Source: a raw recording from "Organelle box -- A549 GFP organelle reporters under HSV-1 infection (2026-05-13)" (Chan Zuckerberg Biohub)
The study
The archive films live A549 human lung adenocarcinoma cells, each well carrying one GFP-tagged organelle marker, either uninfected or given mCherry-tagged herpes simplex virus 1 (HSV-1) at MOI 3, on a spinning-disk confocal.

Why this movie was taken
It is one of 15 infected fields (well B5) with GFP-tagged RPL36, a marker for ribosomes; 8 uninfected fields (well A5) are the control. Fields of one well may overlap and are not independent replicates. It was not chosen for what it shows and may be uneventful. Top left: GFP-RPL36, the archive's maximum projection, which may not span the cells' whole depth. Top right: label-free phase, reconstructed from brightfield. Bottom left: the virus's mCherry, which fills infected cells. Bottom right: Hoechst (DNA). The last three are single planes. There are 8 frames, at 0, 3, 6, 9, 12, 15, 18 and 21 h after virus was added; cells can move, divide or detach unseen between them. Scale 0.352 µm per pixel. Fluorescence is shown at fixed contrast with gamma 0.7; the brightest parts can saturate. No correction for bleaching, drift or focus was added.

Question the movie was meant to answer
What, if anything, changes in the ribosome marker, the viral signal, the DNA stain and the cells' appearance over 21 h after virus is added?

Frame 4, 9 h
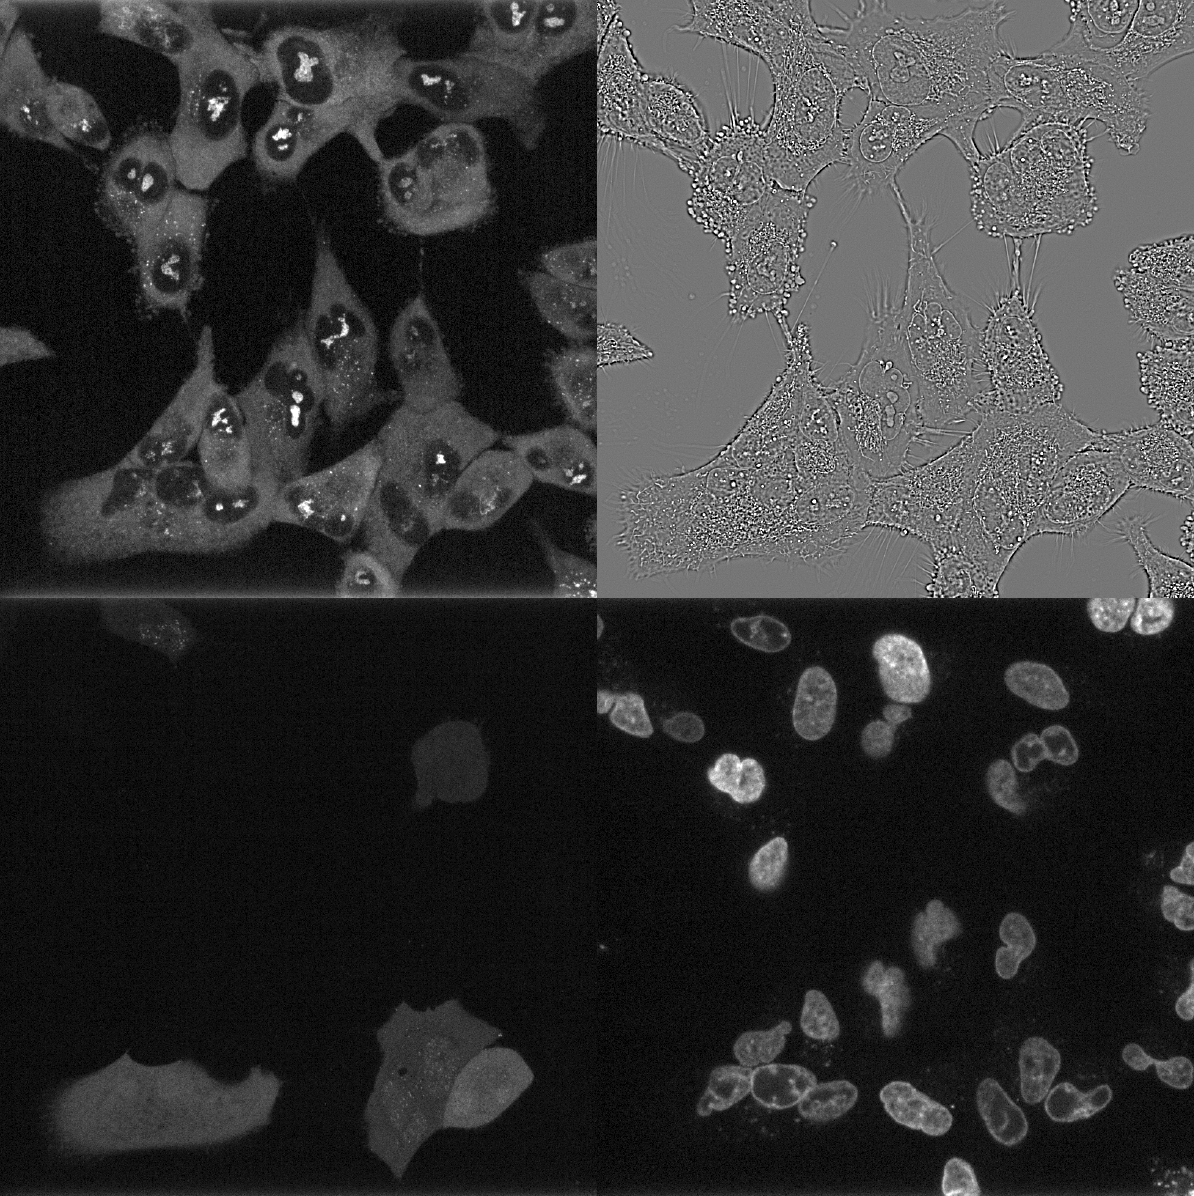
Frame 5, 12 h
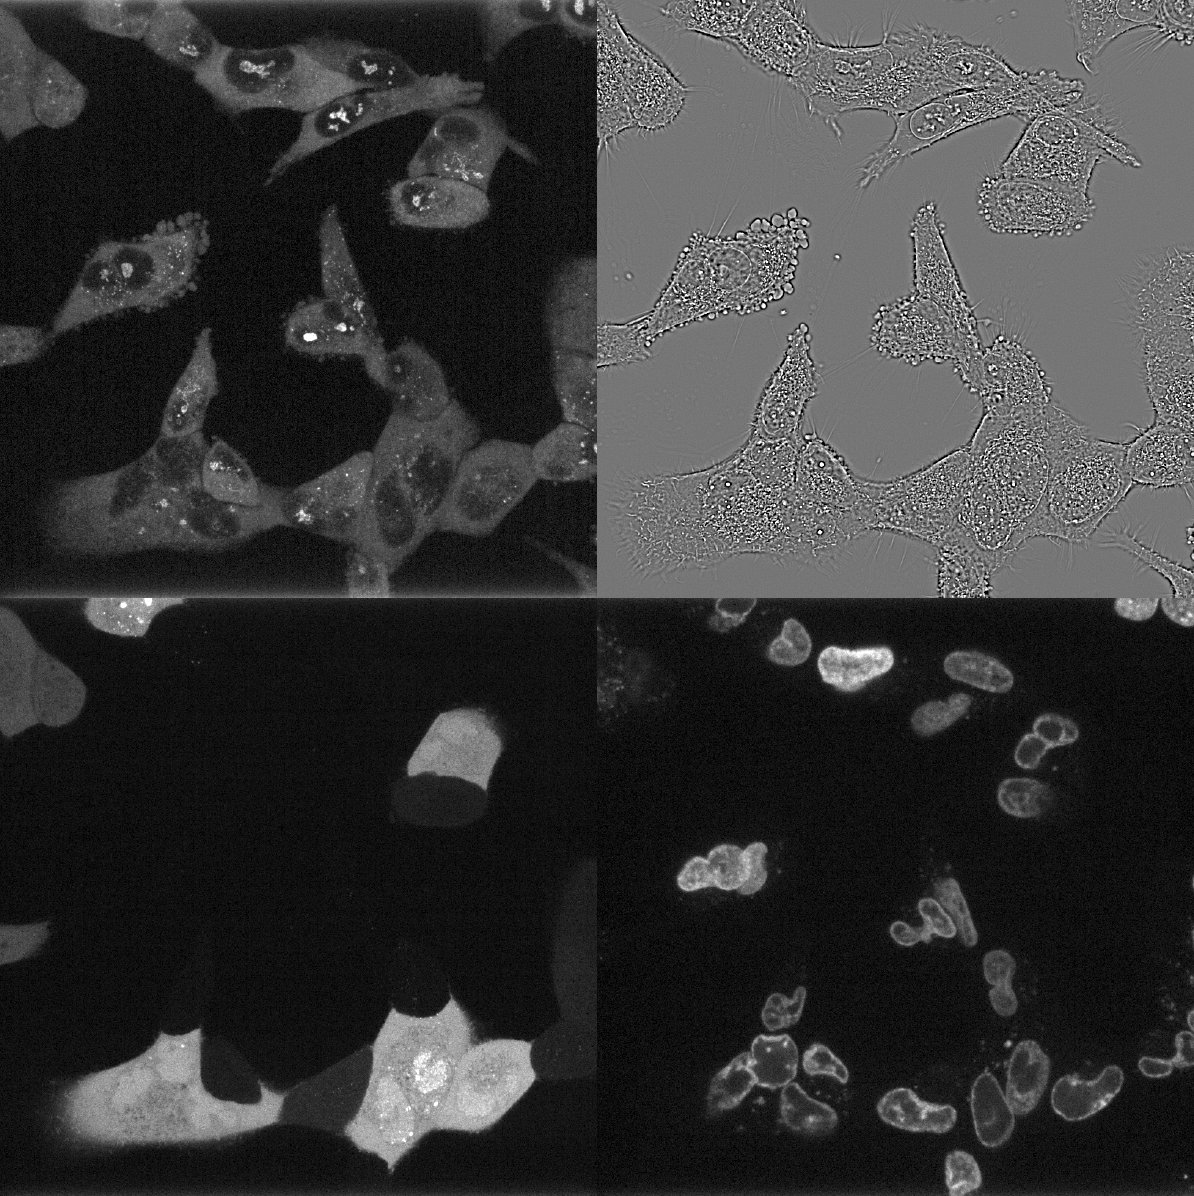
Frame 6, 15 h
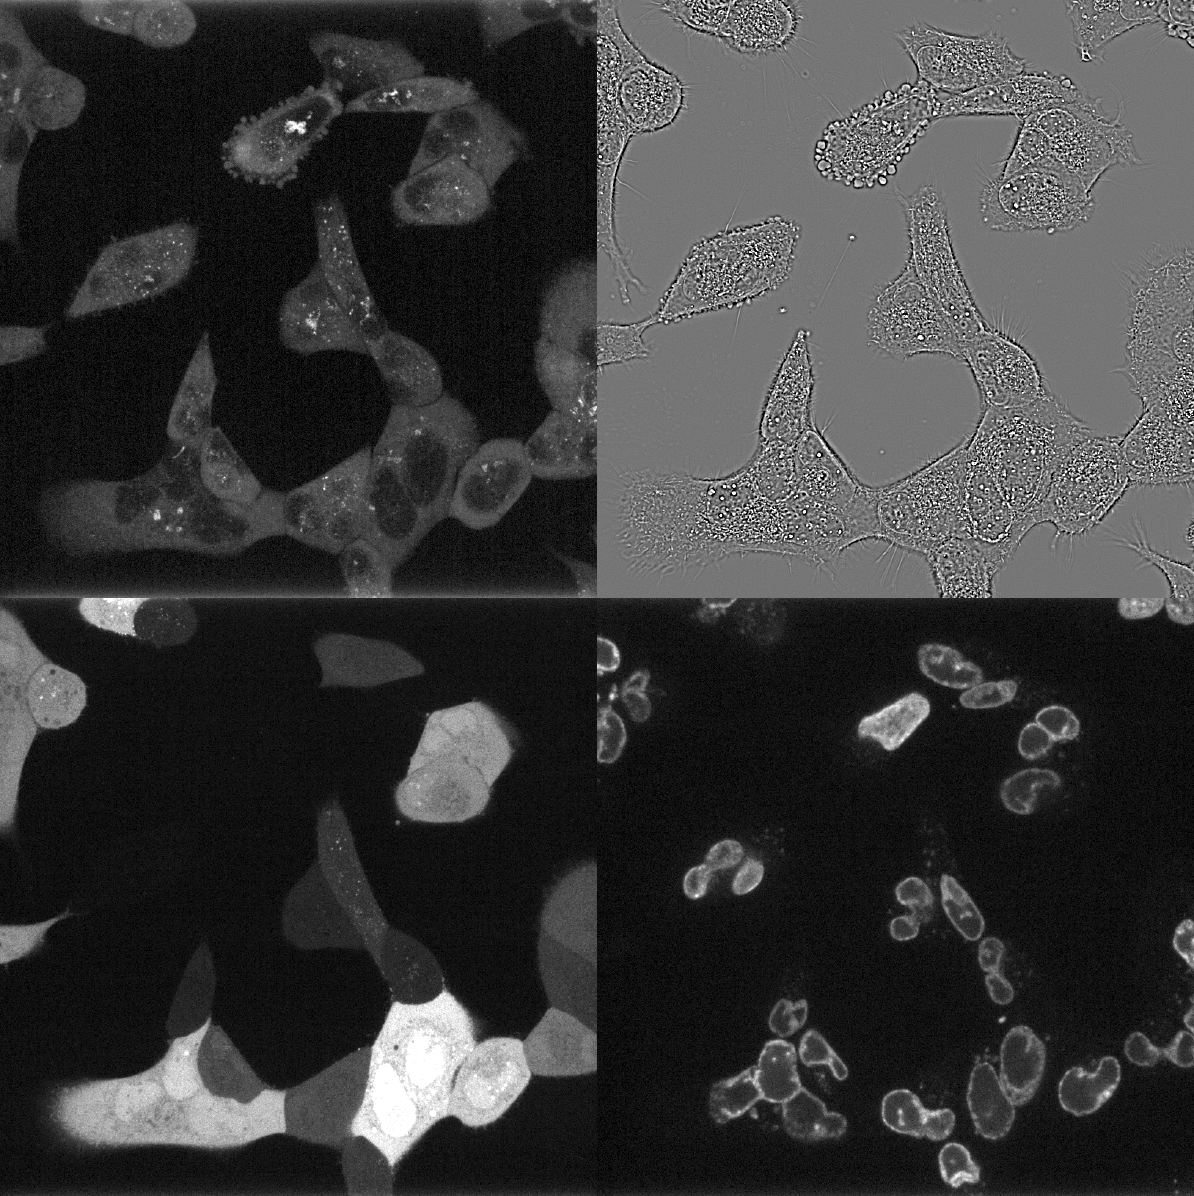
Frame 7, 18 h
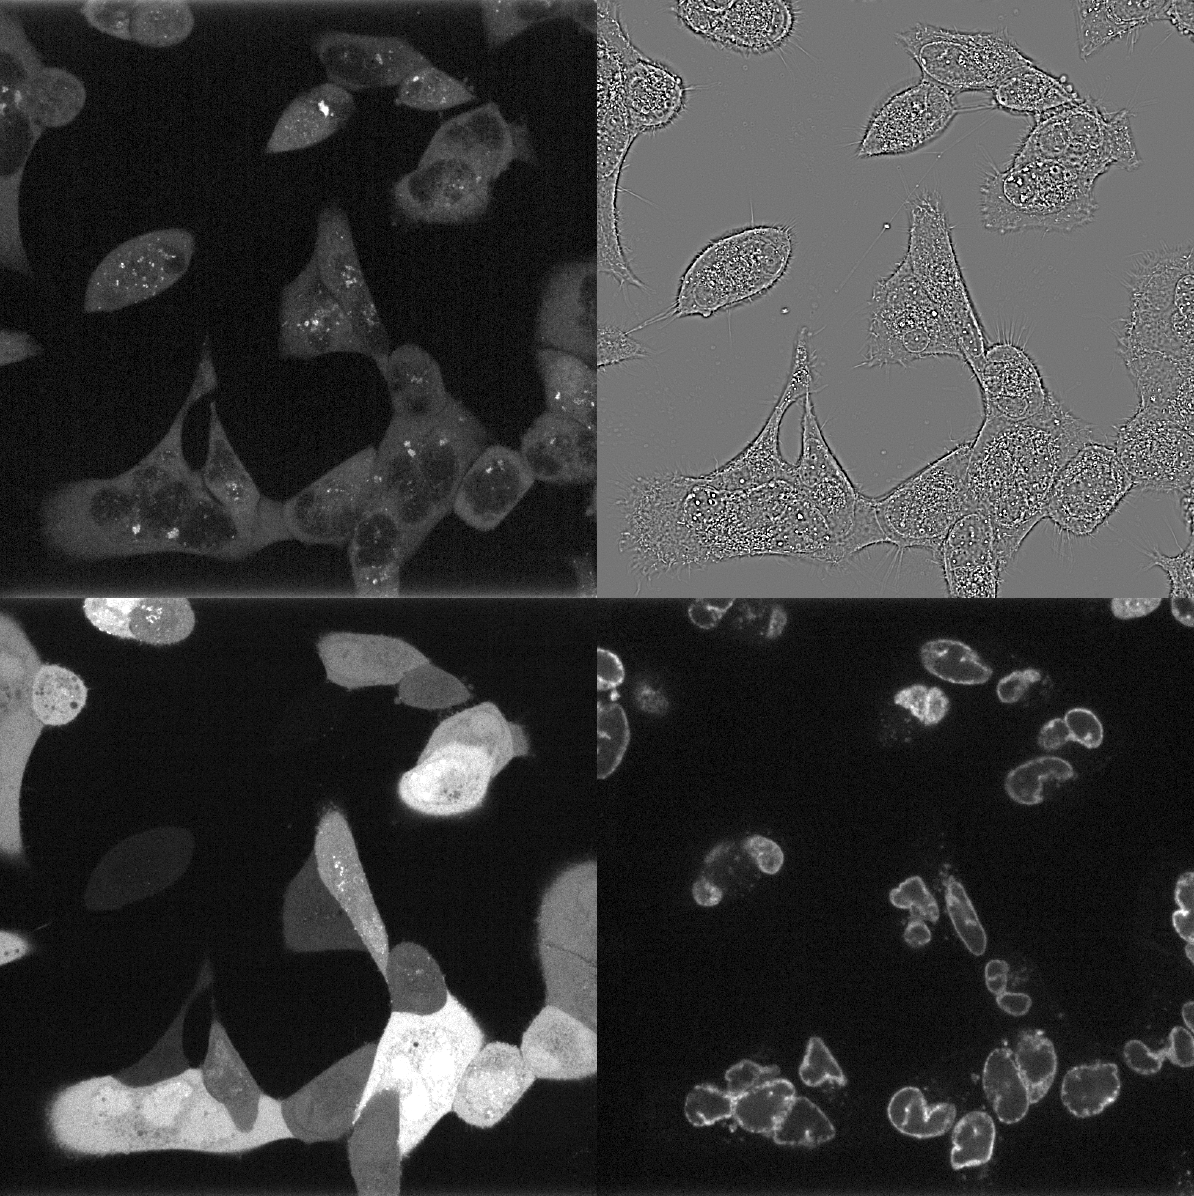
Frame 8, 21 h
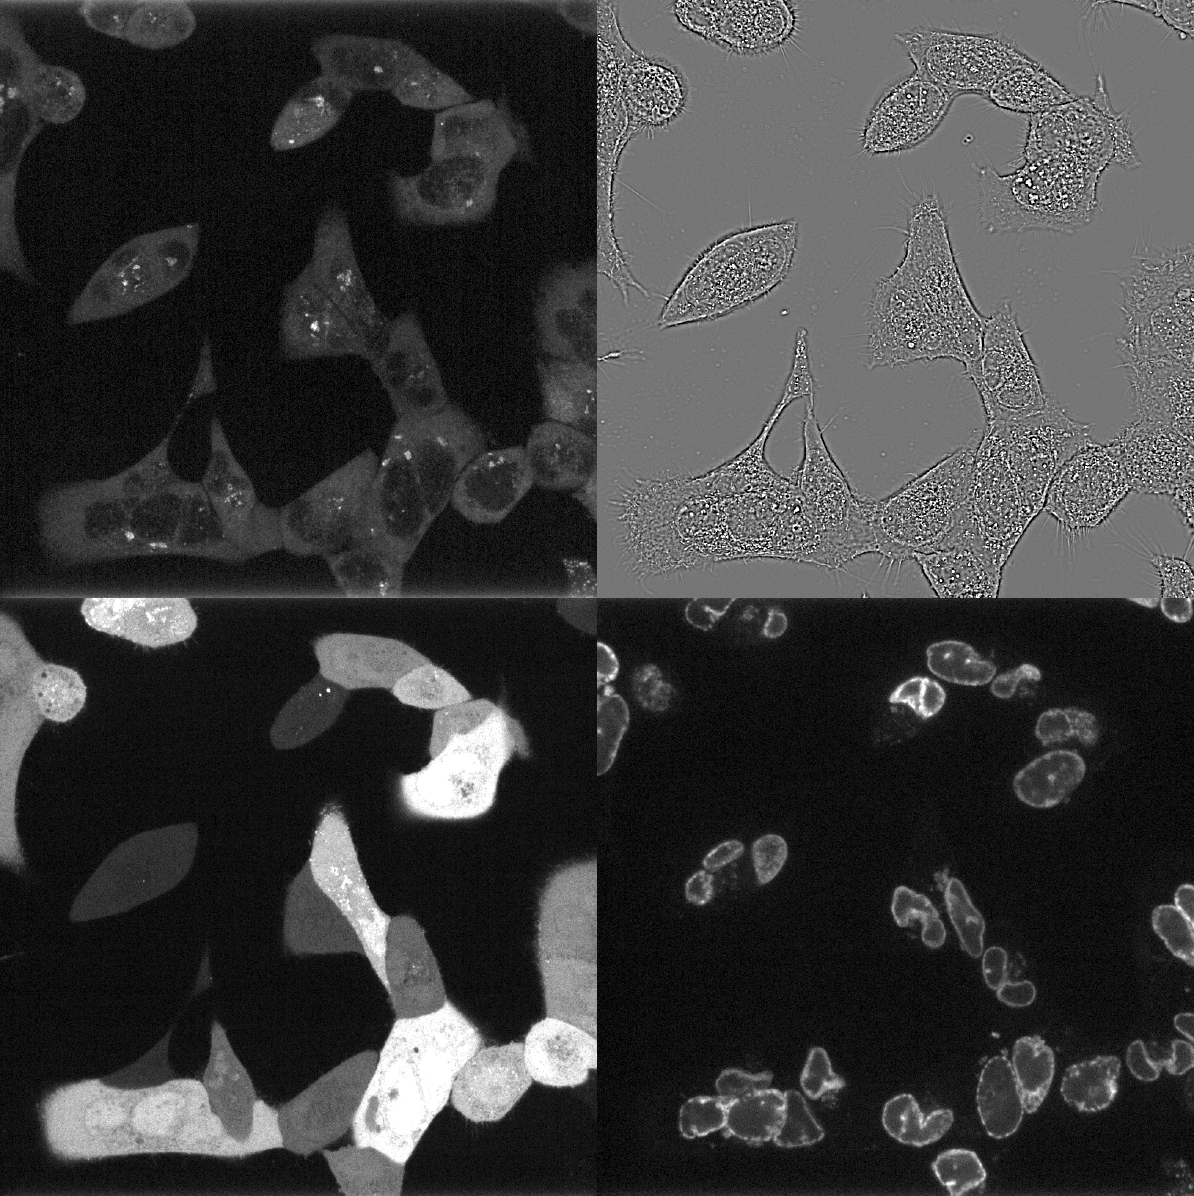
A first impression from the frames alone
Nucleolar loss and viral reporter do not come in a fixed order. One blebbed cell lacks bright RPL36 nucleoli by 9 h without detectable mCherry, and the isolated left cell loses them by 15 h with only a trace. The top cell instead shows a mCherry trace at 18 h while its nucleolus is bright, and fades by 21 h. If nucleolar breakdown followed total viral output, the order should be constant. An early viral protein, incoming tegument, or a stress response could act separately from the reporter's promoter. Reporter maturation time and detection threshold could also create part of this spread.

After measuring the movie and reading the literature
Nucleolus fading and virus reporter: loosely timed
In herpes-infected lung cells the bright ribosome-protein spot in the nucleus fades around the time the virus's red reporter appears; of three cells checked closely, one dimmed before red was detectable, one changed in the same 3-hour step and one stayed bright after turning red, and detection limits may explain much of this.

The tests that would decide this, fine time sampling and blocking viral steps, cannot be run on eight frames. What follows is order at 3 h steps in one infected well.

In two uninfected fields GFP-RPL36 nucleoli keep their contrast for 21 h (field medians 80-115); in four infected fields it falls from 102-143 to 16-21. The loss is real and is not bleaching.

Of the three named cells, one supports each order and one supports neither. The cell above the lower-middle group dims at 9 h (44 to 21) with mCherry at background and turns faintly red at 12 h. It began dim, keeps two faint nucleoli, and its reporter, extrapolated back, would have been under the detection limit at 9 h (inference). The isolated left cell gains mCherry and loses most, not all, nucleolar signal within 12-15 h. The top cell is faintly red at 18 h with an undiminished nucleolus, and at 21 h keeps half its contrast beside 18-fold more mCherry. The first and third do not share one lag at the detection threshold; that rests on one cell each.

Wider counts lean to an ordinary account but are mixed. Of 14 strongly red nuclei with bright nucleoli, about 9 lie in multinucleate cells sharing one mCherry level, where fusion probably delivered the red. About 9 credible dim, non-red cells were red one frame later, 9 of 9, judged unblinded. In automated links 13 of 21 dim nuclei turned red against 25 of 73 bright ones (p=0.04), yet no single frame is significant and 8 of 21 stayed negative. Non-red nuclei match uninfected ones at 6 and 9 h, but are dimmer at 15 h (n=17) and decline faster per frame (0.77 vs 0.96). Some dimming before detectable red is therefore likely.

GFP is a projection and mCherry a single plane, so depth could create single reversals in rounded cells, though not the overall loss.

The best reading is one asynchronous infection with two loosely timed readouts, blurred by threshold, sampling and fusion. An early trigger separate from the reporter is untested; the record does not name the promoter, and mCherry is not total viral output.

HSV-1 disruption of nucleoli by separable routes is known (nearest), as is reporter onset spread above 3 h. What is left as new is RPL36 and its loose order in a few live cells.

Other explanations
1. An early viral step, acting before and partly apart from the reporter, drives loss (the reader's idea). About 15%. For: cell 1; still-negative infected nuclei at 15 h are dimmer than uninfected (48 vs 90, p=0.005, n=17); per-frame decline of negative nuclei 0.77 vs 0.96. Against: mCherry-negative nuclei equal uninfected at 6 h (86 vs 88, p=0.29) and 9 h (87 vs 90, p=0.66), and not significantly lower at 12 h (69 vs 89, p=0.15). A general effect of incoming tegument is thus not seen, though few affected cells would be missed. Untested: which viral step.

2. One constant lag hidden by sampling. About 5% in strict form. Cell 1 (half-loss 6-9 h, onset 9-12 h) and cell 3 (onset 15-18 h, half-loss about 21 h) do not overlap at threshold. It survives if cell 1 was mistracked or if reporter output differs strongly, and then merges with the best explanation. Not excluded.

3. General stress or rounding. About 5%. Cells bleb before turning red, but cell 3 at 15 h (134) and cell 2 at 12 h (54-62) bleb with bright nucleoli.

4. Imaging artefact. About 5% for the trend; larger for single reversals. GFP is a maximum projection that may not span the cell, so a nucleolus out of range could look lost and cytoplasmic spots can be counted inside a nucleus. mCherry and Hoechst are single planes, so weak mCherry in a rounded cell may be missed. 8-bit gamma display and clipping limit faint and bright ends. Uninfected fields rule out bleaching as the trend's cause; they do not rule out depth effects in infected, rounded cells.

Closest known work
NEAREST OPENED: PMC3019417 (read whole; meeting abstract): HSV-1 redistributes nucleolin, fibrillarin, B23, UBF and RNA polymerase I from nucleoli; UL24 is needed for nucleolin and involved for B23, not for fibrillarin, UBF or Pol I. Same: nucleolar breakdown by separable viral routes. Differs: no RPL36, no single-cell order against a reporter.

PMC2885023 (passages): UBF partly relocates by 7 h; B23 little affected until after 8-14 h. Same: similar window, protein-specific timing. Differs: other proteins, no live tracking.

PMC5671993 (passages): mCherry onset varies by more than 3 h between HSV-1-infected Vero cells at MOI 5. Same: asynchronous reporter. Differs: no nucleolus.

PMC10374626 (passages): fixed single-cell HSV-1 state map with C23 nucleoli segmented; states that HSV-1 modifies nucleoli. Differs: no RPL36, no such ordering in the passages read.

PMC7948757 (passages): ICP0/gC dual reporter stages host remodelling; no nucleolar passage returned. PMC5676043 (passages): 400 tagged host proteins under HSV-1; no nucleolar passage returned.

PMC5923502 (not opened, abstract): NOP53 leaves the nucleolus; no obvious translocation with an ICP4-lacking mutant.

LEFT AS NEW: only RPL36 as the marker, and its loose order against a reporter in a few live cells. Papers were mostly read in excerpts, so absence is not proven.

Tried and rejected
First segmentation gave no output; replaced by a faster one. Bleaching rejected by uninfected fields. Uniform dimming before reporter onset: not found at 6 or 9 h, not significant at 12 h, present in the few negatives at 15 h, and hinted at by per-frame decline, so not wholly rejected. Counting all 37 off-diagonal nuclei as exceptions was rejected after the montage. Nuclei with two negative frames before turning red halved contrast more often than those staying negative (22% of 27 vs 9% of 32), untested and not used. Nearest-neighbour links are rough in moving, fusing cells, so lags are given only for the named cells. No call was left to hand-track more cells or to blind the montage.

